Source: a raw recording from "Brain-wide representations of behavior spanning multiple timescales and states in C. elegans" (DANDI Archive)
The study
The authors image calcium in neurons across the head of freely crawling adult C. elegans while measuring locomotion and feeding with a separate camera. They ask how neurons represent behaviour, over which timescales, and how this depends on the animal's state.

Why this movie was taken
It is one recording of many, from the animals given one brief heat pulse midway; it was not selected for what it shows. Young adult, NeuroPAL strain SWF702. An infrared laser warms the worm by about 10 C for 1 s at about 16 s in the clip; the warming is gone within 3 s. Left: nuclear GCaMP (brighter when calcium rises) as recorded, turning with the head. Top right: the same, centred and rotated to hold the head roughly still. Bottom right: calcium-insensitive red nuclear markers, aligned alike; changes shared with this panel are motion or focus. Spinning-disk volumes every 0.6 s, 100 frames, 0 to 59.56 s (volumes 775-874 of 1615); 0.36 µm per pixel. Maximum depth projection, lightly smoothed, so nuclei at different depths overlap; fast movement smears them. Contrast is fixed; bleaching is not corrected. Neurons are not identified, and the view may be rotated or mirrored.

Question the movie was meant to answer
Does GCaMP signal in head neurons change around the heat pulse or as the animal moves, in which nuclei, when and for how long?

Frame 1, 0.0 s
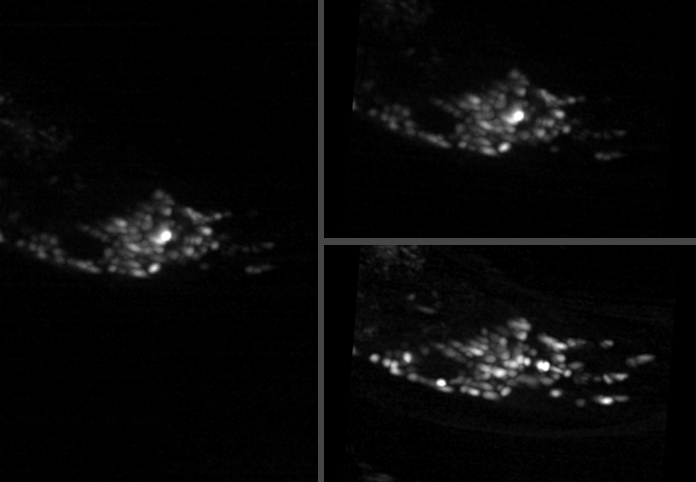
The brain of an adult worm is being recorded while it crawls: about 300 neurons make up the whole nervous system, and many sit in the head ganglia around the pharynx and nerve ring, where sensory cells, interneurons and head motor neurons connect. The crowded nuclei are probably those ganglia. Sparser nuclei extend toward what is likely the nose, and a file of nuclei trailing the other way along one edge is probably the retrovesicular ganglion and start of the ventral cord. When a neuron depolarises, calcium enters through voltage-gated channels and spreads to the nucleus, so nuclear GCaMP follows activity with a lag of around a second.

The heat pulse at 16 s will test how a brief noxious stimulus spreads from thermosensory cells into the circuits for reversal, turning and feeding, and whether its effect outlasts the warming.

For now the animal is unstimulated. GCaMP is uneven: most nuclei are dim to moderate, while one deep in the main cluster and another on its ventral-looking edge stand out without equally bright partners in the red markers. They may be active, but expression also differs between cells, so one frame cannot separate high calcium from abundant sensor.

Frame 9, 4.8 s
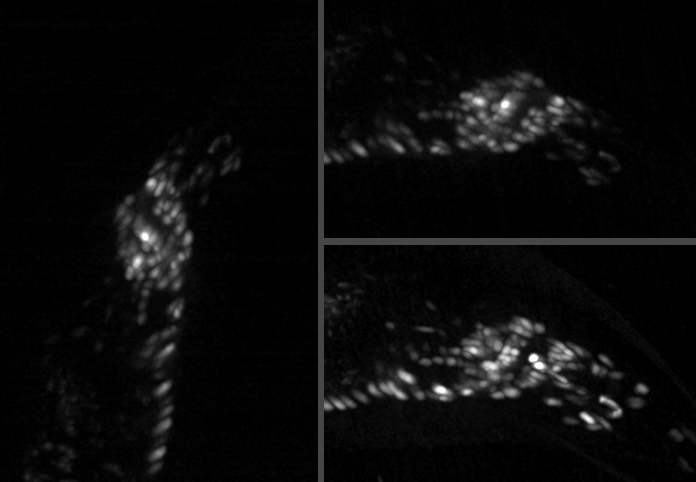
The worm is passing from one head bend to the opposite one. Over about 4 s its head swings through roughly a quarter turn as the body's dorsal-looking curve straightens near the head, and by 4.2-4.8 s the nose flexes toward the ventral-looking side. A new bend forming at the nose as the older one unwinds behind it suits forward undulation, though the tracked view cannot exclude a steering movement. In other work, opposing head motor neurons such as SMD and RMD alternate with such bends.

Some calcium signals change as well. The ventral-edge nucleus fades, while one in the dorsal-looking rear of the main cluster stands out from 2.4 s and another toward the nose brightens by 4.2-4.8 s, without similar changes in the red markers. These are probably activity changes accompanying movement, but overlap leaves that uncertain. The deep bright nucleus remains prominent, though smaller and somewhat weaker. The brighter ventral cord nuclei are less informative, because the red markers brighten there too.

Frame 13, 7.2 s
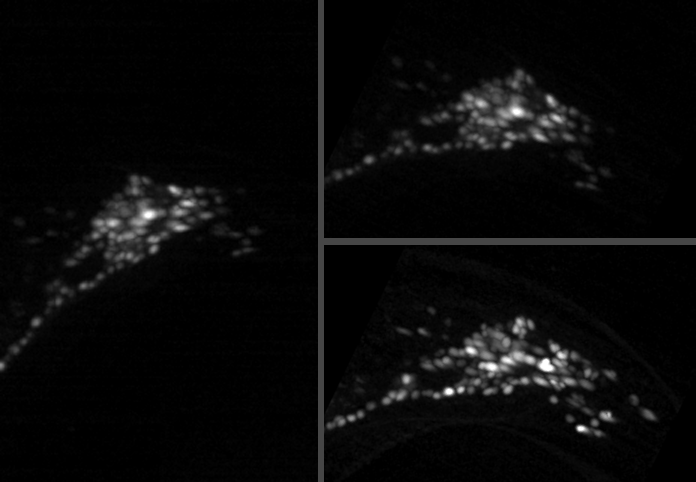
The worm's ventral-looking bend is deepening and spreading backward, which strengthens the case for forward crawling. At 4.8 s it was mostly in front of the ganglia, with the cord fairly straight. By 6.6-7.2 s the ganglia and anterior cord lie along one continuous curve. In other work, motor neurons and stretch feedback pass each bend to the body behind; this movie shows only the bend's progress.

One nucleus on the front ventral-looking edge of the main cluster brightens by about 6.0 s and remains clear at 6.6 s, without a matching gain in the red markers. It may be active with the ventral bend, but its identity is unknown. The dorsal-looking rear nucleus stays prominent through 6.6 s, then stands out less, while the deep bright nucleus persists; bending now packs nuclei together, so their 7.2 s levels are uncertain. The cord's smearing comes and goes in both markers, confirming that its earlier brightening was not reliable calcium evidence.

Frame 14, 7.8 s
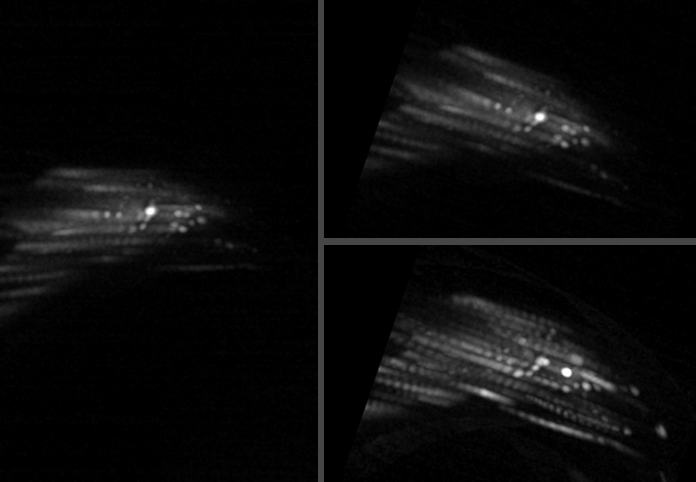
The head is displaced briefly along roughly its own long axis relative to the microscope, well before the heat pulse, while the worm is crawling forward (recorded mean about 0.04 mm/s, with no reversal longer than 1 s). Many nuclei in both GCaMP and the red markers are drawn into parallel, often beaded trails, because successive depth planes catch them at different positions. A few, including the deep bright neuron, stay compact near their earlier places, so the displacement took up only part of the 0.6 s volume. Most trails extend away from the nose, as a sudden backward movement would give. With forward crawling recorded, a stage correction during tracking, or a flinch of well under a second, is the likelier cause.

The widespread dimming of GCaMP is not evidence that neurons fell silent. Smearing spreads their light without removing it: summed over the ganglia, GCaMP relative to the red markers stays within about 5% of its earlier level. The deep neuron's nucleus remains the most conspicuous, though its calcium cannot be compared reliably in this one volume.

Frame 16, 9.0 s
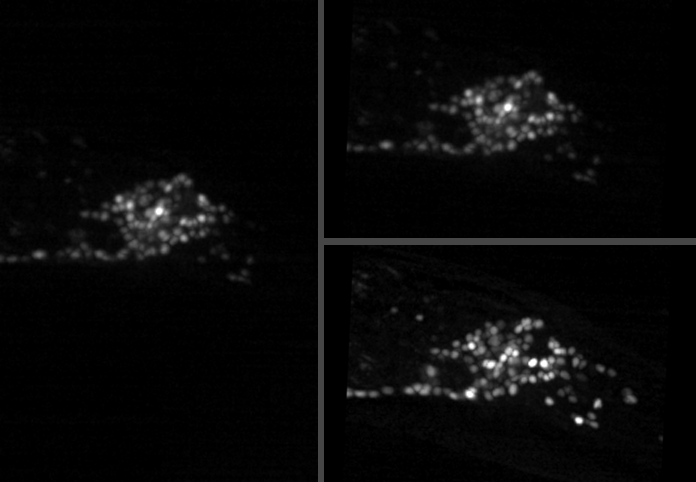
The worm is still crawling forward (recorded mean about 0.04 mm/s) and its head is at the ventral limit of an undulation. Its heading turns ventrally until 8.4 s and then stops, while the nose stays flexed to the ventral-looking side. The cord, still curved and sweeping sideways at 8.4 s, is almost straight by 9.0 s. The posture resembles that at 4.8 s, with the visible bend again mostly ahead of the ganglia. A bend that appears to return toward the nose could suggest backing, but the recorded velocity does not support it, so the posture of the head alone is a weak guide to direction. In other work, head motor neurons such as SMD and RMD alternate to produce these swings; none can be identified here.

Sharp nuclei show that the dimming at 7.8 s was smear. The deep neuron remains bright. The dorsal-looking rear nucleus is a little weaker at 9.0 than at 8.4 s but still more than twice as bright as a typical nucleus, without a red-marker match, so it stays active as the worm runs forward. One posterior cord nucleus now outshines its neighbours in GCaMP but not in the red markers, perhaps from motor activity, though smear hides when it rose.

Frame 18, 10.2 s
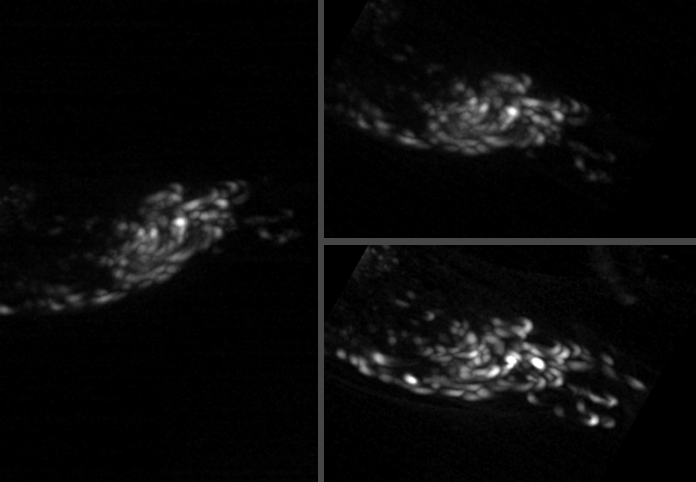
The worm's head and anterior cord are bending toward the dorsal-looking side, the next half-cycle of forward undulation (recorded mean about 0.05 mm/s). The nearly straight cord curves by 9.6 s, and by 10.2 s the ganglia have swung dorsally, while the nose still points somewhat ventrally relative to them. The new curve seems to lie behind the nose rather than start there. That would suit a bend travelling forward during backing, but the animal is recorded moving forward, so the nose is probably making its own smaller steering movement on top of the body's bend. Most of the body is out of view.

Curved trails in both markers show that the head was still rotating during the volume at 10.2 s, so fainter GCaMP is not evidence of neuronal silencing. The deep neuron stays brightest throughout. What appears to be the posterior cord nucleus remains bright at 9.6 s, without a red-marker match, but reaches the edge of view, so its later activity is uncertain.

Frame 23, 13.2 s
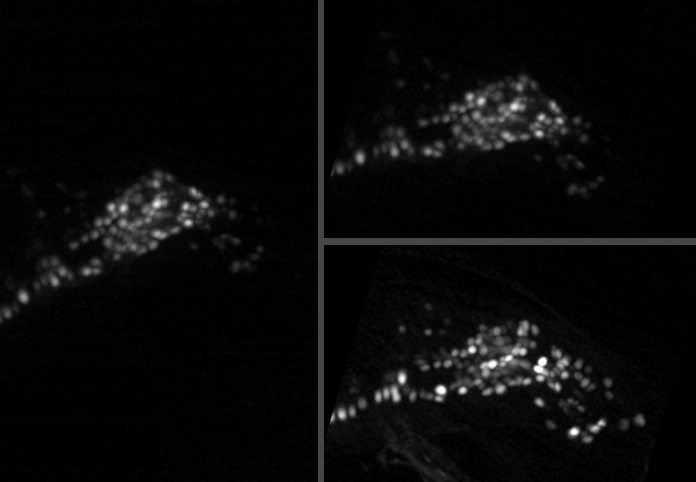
The worm completes its dorsal-looking head swing, then swings ventrally, still crawling forward and before the heat pulse. The dorsal swing slows between 10.8 and 12.0 s, when it reaches its limit. By 12.6 s the cord is straightening as the nose flexes ventrally, and by 13.2 s the whole front of the head has turned that way. The new bend starts at the nose, as expected in forward undulation, and the dorsal limits near 4 s and 12 s put one full cycle at roughly 8 s.

The bend also deforms the cord: its nuclei are spaced and elongated while it lies on the outside of the curve, then become rounder and more crowded at 13.2 s in both markers, a mechanical effect rather than calcium.

The deep neuron's GCaMP is declining slowly, and by 13.2 s its disc signal is roughly 40% below its level in the first two seconds, more than the red markers lose and while GCaMP across the ganglia holds steady. Its calcium is probably falling as the forward run continues. The dorsal-looking rear nucleus stays well above its neighbours from 10.8 to 13.2 s, through both bend directions, so its activity follows forward running better than dorsal bending.

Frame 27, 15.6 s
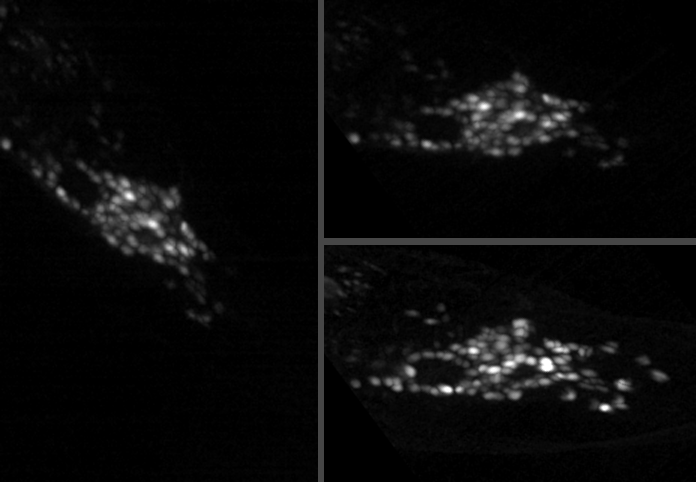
The worm is carrying its ventral-looking bend backward along the body as it keeps crawling forward (recorded mean about 0.04 mm/s) and feeding, with the pharynx pumping about twice a second up to this point. Nose flexion is strong by 14.4 s. The ganglia and anterior cord then swing round in turn, and by 15.6 s the nose lies more nearly in line with them, so the front of the head is unbending as the curve passes behind it. This is just before the stated pulse time: a steady forward run with feeding is the baseline for the heat response.

The deep neuron is at its weakest so far near 14.4-15.0 s, close to half its starting GCaMP, with a slight recovery by 15.6 s. The likely dorsal-looking rear nucleus brightens from 13.8 to 15.6 s, to more than three times a typical nucleus, without a matching gain in the red markers. It is therefore active, if this is calcium, through a ventral bend as well as dorsal ones, which links it to the forward run rather than to bend direction. Cord nuclei stretch crosswise, then lengthwise, in both markers, which is motion smear.

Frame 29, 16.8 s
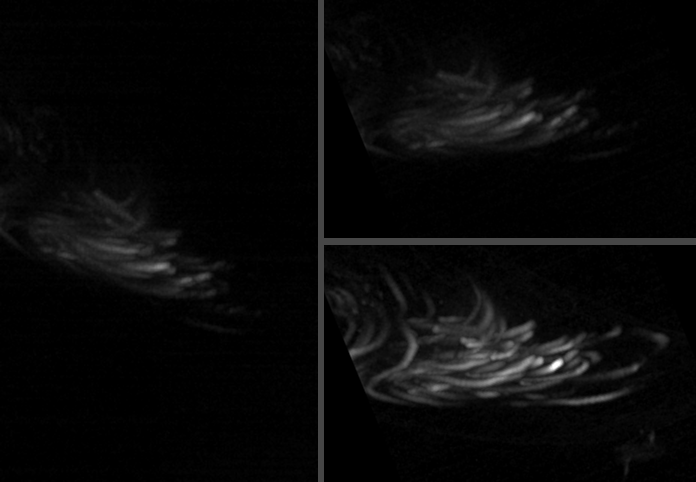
The worm begins a heat-evoked escape, most likely: its recorded reversal starts at 16.8 s, within about a second of the stated pulse time. Its head lurches violently, and nearly every nucleus becomes a long trail running mainly lengthwise and away from the nose. At 16.2 s the ganglia were still sharp and only some nuclei, mostly toward the nose, were stretched. The trails curve toward the rear, so the head probably rotated or bent as it moved. In other work, the thermosensory neurons AFD and FLP, with the interneuron AIB, mediate withdrawal from heat at the head (PMC3308950), and AVA is active during backing (PMC8439659).

GCaMP shows no widespread rise. At 16.2 s the deep and dorsal-looking rear nuclei simply stay bright. At 16.8 s GCaMP across the ganglia drops instead, to about 60% of its earlier level relative to the red markers. Smear alone does not explain this, because the trails at 7.8 s kept their full light. Other heated worms dip at the pulse and an unheated one does not. Heat probably dims the sensor itself, so the drop need not mean that neurons fell silent, and it can mask early calcium rises.

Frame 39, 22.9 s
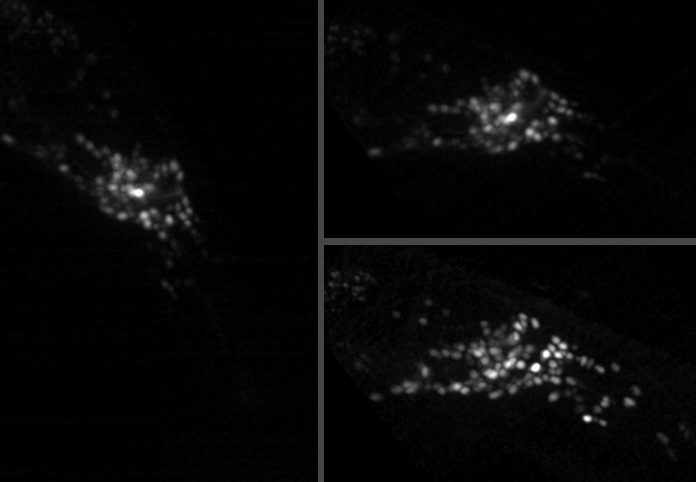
The worm backs away from the heat throughout (recorded mean about 0.1 mm/s backward), and it also stops feeding: pumping falls from about 2 per second to almost none. The warming is gone within 3 s, but the reversal outlasts it. The ganglia tilt dorsally at 18.0-18.7 s, and by 19.9 s nose, ganglia and cord share one deep dorsal-looking bend. The head then swings more than a quarter turn ventrally by 22.3-22.9 s, still during backing, as the body retraces its curve.

The general GCaMP dip recovers over about 3 s, from roughly 83% of baseline at 17.4 s to near normal by 19.9 s, with no brain-wide surge. Individual neurons change more. The rear dorsal-looking nucleus, bright during the forward run, no longer stands out in the sharp volumes from 17.4 s and stays dark. The deep spot becomes two-lobed by 18.0-19.3 s and its GCaMP nearly doubles by 22 s, against a flat red signal. A ventral-edge nucleus also doubles its GCaMP/red ratio from 18.6 to 22.3 s; its dimming at 22.9 s is shared with the red markers. The head ganglia have thus exchanged one activity pattern for another, as forward and reversal circuits would. Cord brightening at 21.1-21.7 s is shared with the red markers.

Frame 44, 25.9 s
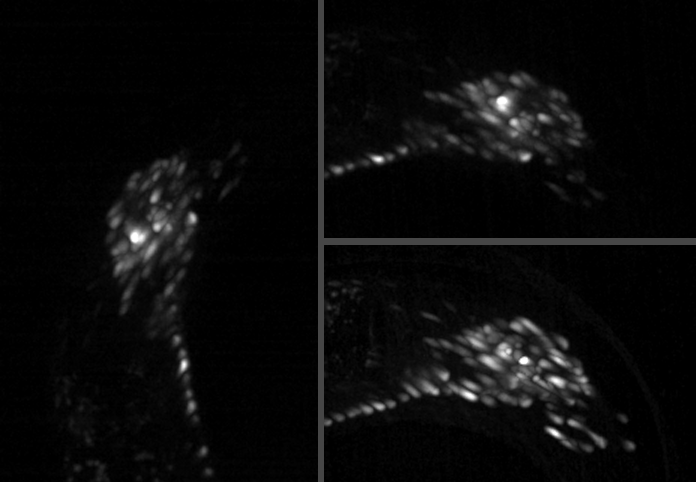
The worm is still backing, about 7-10 s after the heat pulse, and its recorded reversal ends at about 25.9 s. Its ventral-looking bend spreads across the anterior cord, ganglia and nose, yet the whole head rotates more than a quarter turn dorsally. A worm following this curve forward should turn ventrally; retracing it backward turns the head the other way. By 25.9 s the cord is unbending while the nose stays flexed, which also suits a bend moving forward along the body. Feeding has not resumed.

The deep neuron, or pair, keeps gaining GCaMP and by 25.9 s is more than twice as bright as just after the pulse, whereas the rear nucleus of the forward run stays dark. A signal that builds through a reversal and peaks near its end is the pattern reported for AVA (PMC8439659), though identity is unknown here. One cord nucleus outshines its neighbours at 24.1 s and again at 25.3-25.9 s, and a ventral-edge nucleus of the main cluster strengthens by 25.3 s, neither clearly matched in the red markers. The cord cell could be a motor neuron, but a posterior cord nucleus also stood out during the earlier forward run, so a role in backing alone is not established. Lengthwise smear at 25.9 s obscures most other nuclei.

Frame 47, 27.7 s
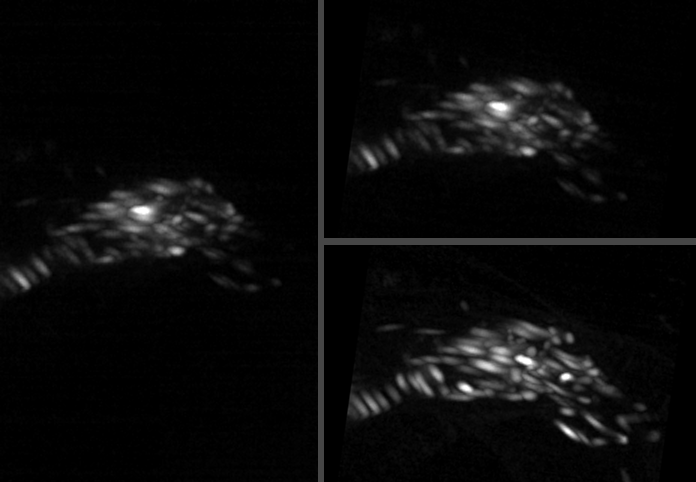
The worm has stopped backing and sets off forward, about 10-12 s after the pulse, with a deep ventral head swing. The recorded reversal ends at about 25.9 s, and forward speed then reaches about 0.1 mm/s, the fastest forward crawling so far. At 26.5 s its cord is almost straight and its nose flexed ventrally. By 27.7 s the head has swung about a sixth of a turn ventrally, reversing the dorsal rotation seen before. The cord and ganglia sweep round together, with the nose still flexed, so the body is following a ventral curve that lies partly out of view. In other work, reversals are often followed by such ventral re-orientation.

The deep neuron stays brightest, near its peak, so its calcium outlasts the backing by at least a second or two. The ventral-edge nucleus remains prominent at 26.5-27.1 s. Two or three cord nuclei outshine their neighbours then, and one still does at 27.7 s. Their persistence into forward crawling weakens the suggestion of an A-type motor neuron, although nuclear calcium decays slowly. Crosswise smear in both markers confirms the cord's sideways sweep and limits finer comparison.

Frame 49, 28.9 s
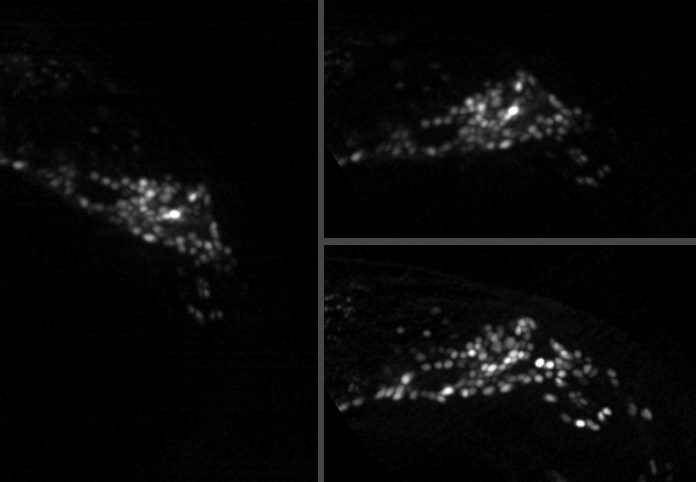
The worm is crawling forward quickly (recorded mean about 0.1 mm/s), about 12-13 s after the pulse, and carries its ventral head swing further. The ganglia turn most between 27.7 and 28.3 s, then more slowly, adding about a ninth of a turn in all. The cord straightens while the nose stays sharply flexed, so the visible bend is concentrated ahead of the ganglia, as at 13.2 s in the earlier forward run. Feeding is still absent although the worm runs forward again.

The rear dorsal-looking nucleus, dark throughout the reversal, is brightening again by 28.9 s without a red-marker match, about 3 s after backing ended, so its activity returns with the forward run. The deep neuron is still brightest but has begun to fade. A nucleus on the front dorsal-looking edge also stands out without an equal red-marker match, though earlier smear hides its onset. One posterior cord nucleus still outshines its neighbours in GCaMP only. A bright ventral-edge nucleus remains, though its match to the earlier one is uncertain. Faint speckles behind the ganglia appear in both markers and are probably autofluorescent gut granules brought into view, not recruited neurons.

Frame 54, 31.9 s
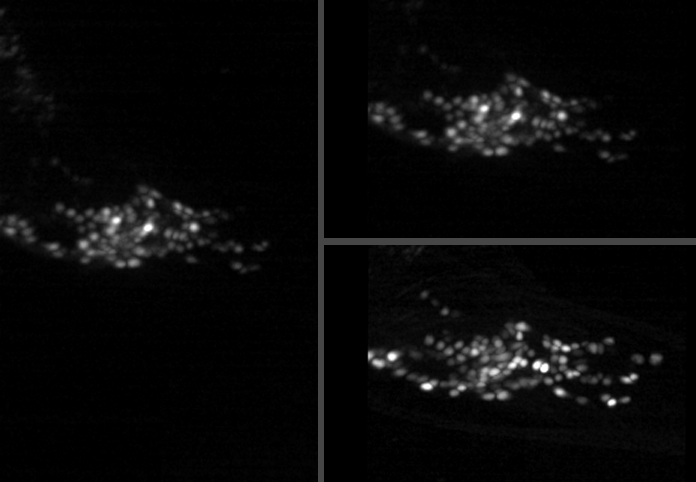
The worm continues its forward run (recorded mean about 0.1 mm/s, slowing to 0.05), about 13-16 s after the pulse, with one ventral and one dorsal head swing. The ganglia turn ventrally until about 30.1 s and pause near 30.7 s as the nose begins to unflex. The head then rotates dorsally by nearly a fifth of a turn by 31.9 s. The cord, straight at 30.7 s, takes up a dorsal-looking curve while the nose still points slightly ventrally. This is the next half-cycle of undulation rather than renewed backing.

The rear dorsal-looking nucleus reaches its highest GCaMP at about 30-31 s, as bright as in the run before the heat, without a red-marker gain. It stays bright through the ventral and dorsal swings, so it follows forward running rather than bend direction. The deep neuron remains the brightest but loses about a tenth of its GCaMP. The two signals are thus moving in opposite directions, as neurons of the forward and reversal states would. A nucleus nearer the nose becomes prominent from about 30.1 s, clearest at 31.9 s, while the front dorsal-looking edge nucleus seen at 28.9 s fades.

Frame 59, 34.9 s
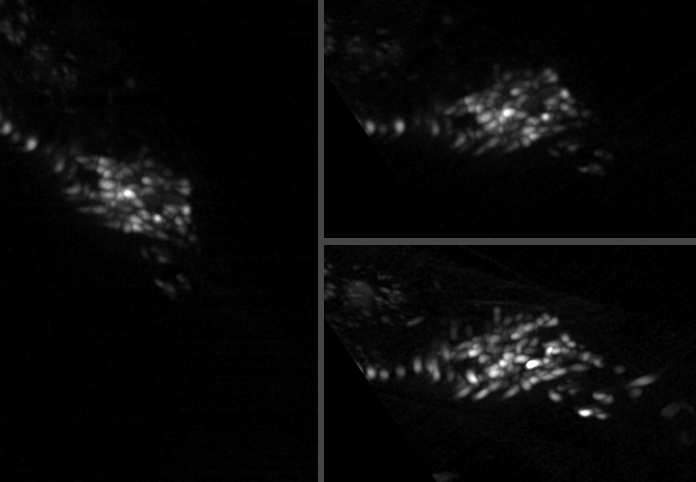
The worm ends its forward run and begins backing again, about 16-19 s after the pulse: the second recorded reversal starts at about 33.7 s. Its nose flexes ventrally first, by 32.5-33.1 s; the ganglia then rotate ventrally by about a tenth of a turn, mostly from 33.1 to 34.9 s, and the cord straightens behind them. The swing begins nose-first while the worm still moves forward and carries on across the change, so nothing in the head's posture marks the switch.

The neurons mark it better. The rear dorsal-looking nucleus, clear at 32.5 s, loses nearly half its GCaMP by 34.9 s without a matching red-marker fall. Its decline starts around 33.1 s, within a second of the reversal. It has now gone dark at both transitions from running to backing, one near the heat pulse and one long after it, which ties it to locomotor state rather than to heat. The deep neuron stays brightest but is near its weakest since recovering from the pulse, so it has not yet answered the new reversal. The nose-ward nucleus persists through the swing. Two cord nuclei outshine their neighbours in GCaMP only at 34.9 s and may be motor neurons, though movement smears that volume.

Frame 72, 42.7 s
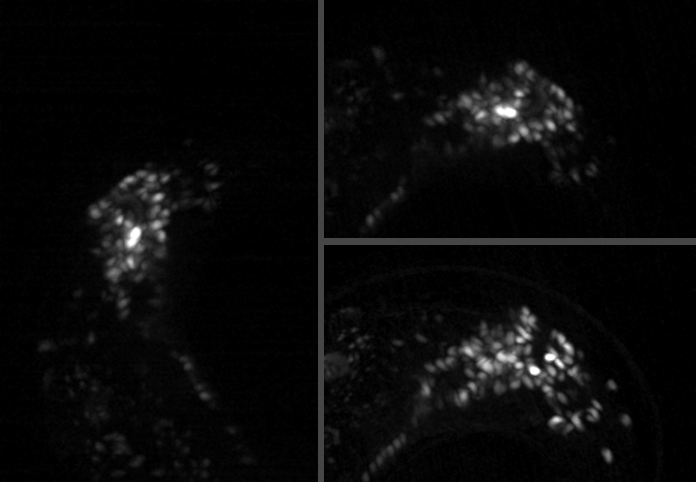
The worm is backing in a long, ventrally curved reversal, about 20-27 s after the pulse (recorded mean about 0.05 mm/s backward, half the speed of the first escape). Its head stays flexed ventrally, yet turns slowly at first and then, mostly after 38.5 s, swings dorsally. By 42.7 s the ganglia have rotated more than a quarter turn and the anterior cord nearly half a turn. Retracing a ventral curve backward does this, whereas following it forward should turn the head ventrally. Coming long after the warming, this could be a lasting effect of heat. No reversal longer than 1 s preceded the pulse in this clip, but unheated worms also back spontaneously, so heat is not shown to be the cause.

The deep neuron starts this interval weak and climbs steadily: its GCaMP rises about 70% from 35.5 to 42.7 s, more than the red markers change, becoming two-lobed by 37.3-38.5 s and then a bright elongated spot. A neighbouring nucleus, perhaps its left-right partner, may be active or overlapping it. A rise that lags the start of backing and keeps building suits reversal interneurons such as AVA, though identity is unknown. The rear dorsal-looking nucleus stays dark. The two cord nuclei lose their prominence, which weakens a backing-motor-neuron reading for them.

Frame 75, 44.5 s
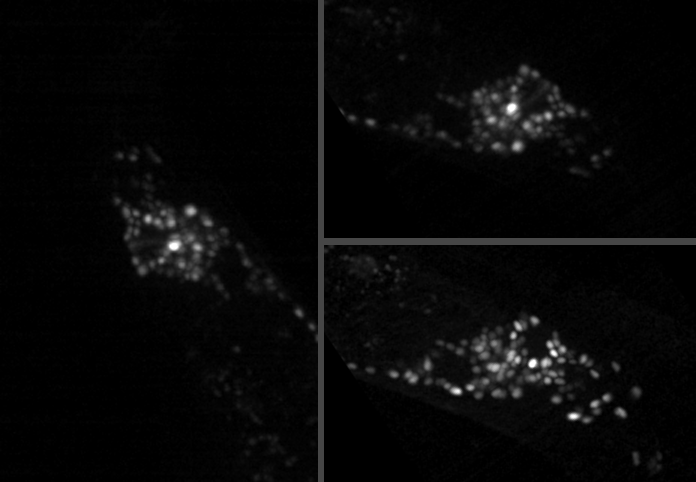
The worm is probably still backing, about 27-28 s after the pulse, with its long ventral bend now unwinding from back to front. The cord has come round almost into line with the ganglia by 43.9 s, while the nose still hooks ventrally; by 44.5 s the nose has largely unflexed. The head swings dorsally by about a sixth of a turn, into line with a cord whose heading barely changes, as expected if it is drawn back along the body's path. A dorsal head swing during forward crawling should instead start at the nose.

The deep paired spot stays elongated to 43.9 s, then becomes one compact spot at 44.5 s. The two nuclei may now overlap, or one may have lost calcium. A ventral-edge nucleus stands out from 43.3 s, and a posterior cord nucleus by 44.5 s, neither matched in the red markers; both may be active. The wider spacing of cord nuclei is mechanical, from release of the bend's compression.

